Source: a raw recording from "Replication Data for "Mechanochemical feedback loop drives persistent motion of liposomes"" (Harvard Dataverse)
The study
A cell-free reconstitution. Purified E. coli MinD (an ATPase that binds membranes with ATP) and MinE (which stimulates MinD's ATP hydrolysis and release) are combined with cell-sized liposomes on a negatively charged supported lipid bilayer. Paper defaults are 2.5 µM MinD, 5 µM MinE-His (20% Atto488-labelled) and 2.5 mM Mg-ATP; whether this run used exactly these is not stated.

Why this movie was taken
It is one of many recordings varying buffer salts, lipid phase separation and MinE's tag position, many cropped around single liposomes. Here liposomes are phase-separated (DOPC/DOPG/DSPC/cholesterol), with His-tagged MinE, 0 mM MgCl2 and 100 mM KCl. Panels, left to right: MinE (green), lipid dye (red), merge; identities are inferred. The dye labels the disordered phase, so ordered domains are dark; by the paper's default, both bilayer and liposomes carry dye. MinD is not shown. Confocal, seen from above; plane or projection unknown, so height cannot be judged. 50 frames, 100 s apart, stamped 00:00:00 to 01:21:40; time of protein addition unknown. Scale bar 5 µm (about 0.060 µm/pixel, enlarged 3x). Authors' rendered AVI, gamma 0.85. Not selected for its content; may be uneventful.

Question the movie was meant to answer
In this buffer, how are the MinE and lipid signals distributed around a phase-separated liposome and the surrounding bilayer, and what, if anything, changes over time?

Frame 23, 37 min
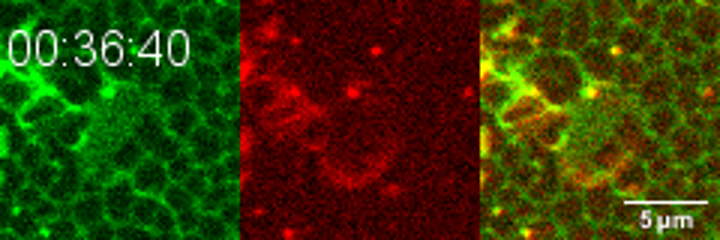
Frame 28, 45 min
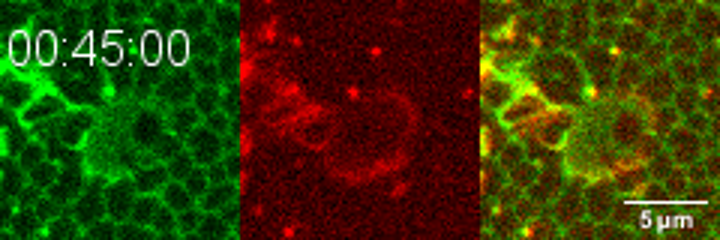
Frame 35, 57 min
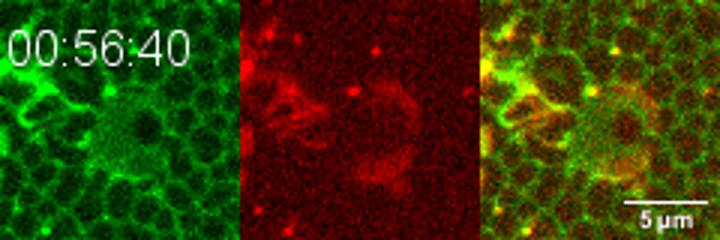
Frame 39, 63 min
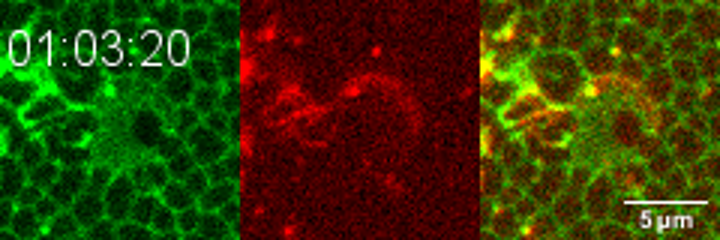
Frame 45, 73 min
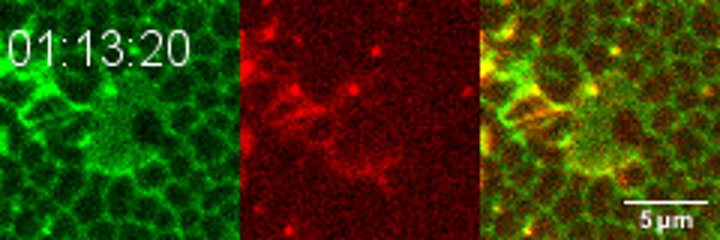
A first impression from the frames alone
The MinE rim marks the receding end of the lipid crescent and seems to change ends when turning reverses. Seen: from about 33 to 72 min the smooth MinE rim is mostly at the end the disordered lipid is leaving. It is at the oval-side end at 45-60 min and at the shortening end at 65-72 min, while the advancing end usually lacks it. At 77 min, when the lipid exchange runs the opposite way, the rim on the crescent opposite the fixed punctum is brightest at its other end, away from the oval, and that end is lost next. Inference: MinE may collect where membrane is peeling from the bilayer or where a phase boundary trails. A rim whose polarity follows direction would couple protein distribution to motion, whether MinE drives the motion or is swept by it. Only one reversal is seen, and the direction at 73 min is ambiguous.

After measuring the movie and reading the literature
MinE often brightens before liposome membrane leaves
As the fluid-lipid patch shifts around the base of one apparently tethered artificial vesicle, the bacterial protein MinE tends to brighten on stretches of rim the lipid is about to leave, but it marks the receding end against the rest of the patch robustly in only one of five testable patches.

The claim needs three tests. Is MinE brighter at the receding end than elsewhere on the same crescent? Does it exceed what membrane age alone gives? Does it change ends on reversal? The first came out mixed, against a general rule. The second is only partly answerable. The third rests on one reversal and is not established. Cause cannot be tested: this movie has no MinD channel, no ATP control and no height information.

MinD binds membrane; MinE follows and ejects it. Here a liposome with ordered and disordered lipid sits on a bilayer beside debris that seems to hold it, and its disordered patches move around the footprint.

In the same-frame test, rim about to lose lipid was brighter than the rest of its crescent in 13 of 20 frames with one baseline and 9 of 20 with the other. One crescent of five supports the claim under both baselines (bottom f28-33, 5/5), one contradicts it (bottom f21-27, 0/5), and three depend on the baseline.

What survives is a tendency over time. Pooled over f20-50, with each angle's time-average removed, MinE is higher where lipid is being lost (-0.23; shifted nulls -0.11 to +0.19). Its excess goes from about 8-10 to 23 in the last 3-5 frames before loss, and 63 of 69 angle-episodes, from about four crescents, end brighter. Age-matched differences are positive in 11 of 12 bins, many of them small. A narrow ridge measure fails for the bottom.

The lipid does reverse near f45-50, but MinE excess is mid-crescent at f47-48, then nearest the retained side.

A side view from the same run, possibly the same liposome, shows the cap turning. MinE on the departing side climbs from 111 to 171 at nearly steady lipid, but MinE on the arriving side climbs too, 112 to 148, and the regression is null. MinE accumulating with time on adhered membrane explains most of this. Two crawling liposomes have MinE at the rear, in 65 of 74 and 25 of 25 frames. That is related polarity, not a repeat.

Could processing have produced it? The AVI is gamma-adjusted, cropped and possibly a single plane; some MinE pixels clip. Baseline choice changes the crescent result, so mesh or gradient contributes. Rim height change remains possible.

The nearest paper I opened, PMC3854456, has MinE peaking at the trailing edge of Min waves. What is new is, at most, a late MinE rise at rim about to lose disordered lipid on one turning liposome. The source paper could not be read.

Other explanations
1. MinE rises specifically before the membrane leaves, beyond age (about 25%). For: late rise, age-matched excess in 11 of 12 bins, mostly small at the top. Against: 0 of 5 frames in bottom f21-27, baseline-dependent in 3 of 5 crescents, null regression in 3841-4.
2. Phase boundary, blind to direction (about 10%). For: green tip on the advancing front in some 3841-4 frames. Against: MinE at that edge is above the inside in only 8 of 19 frames.
3. Fixed gradient, mesh or slow overall rise of rim MinE (about 10%). It explains part of the raw bottom contrast; the change of result with baseline (13/20 against 9/20) shows it matters. Against: time-mean-removed regression beats all time shifts.
4. Focus, height or bleed-through (about 5%). Bleed-through would make MinE follow lipid down, not rise; rim height in this single view cannot be excluded.

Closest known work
PMC3854456 (passages opened) is nearest: in Min waves MinE rises slowly, then sharply at the trailing edge, then both proteins leave. Same: MinE highest late in the bound period. Different: protein waves on a membrane, no liposome or moving lipid patch.
PMC7986748 (passages opened): MinDE cycles deform and spread flat vesicles by adhesion; cites MinE at the rear of MinD zones. Different: no turning liposome in the passages read.
PMC6158289 (passages opened): MinDE sorts other membrane proteins; no liposome motion.
PMC6823393 (abstract only): Min oscillations deform liposomes.
Source paper: title only.
Left as new: at most, a late MinE rise at rim about to lose disordered lipid on one turning liposome.

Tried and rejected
Wrong-centre kymograph made crescents look like blocks; re-centred. Lipid velocity by cross-correlation was unusable, because edges move while peaks stay. Raw end contrast was rejected as sole evidence because of the fixed gradient. Ridge measure null for the bottom. Lipid-change regression null in 3841-4. Advancing-boundary enrichment failed, 8 of 19. Same-frame receding-end test robust in only 1 of 5 crescents. My earlier stronger reading, that MinE marks the receding end as in crawling, was narrowed after a check.

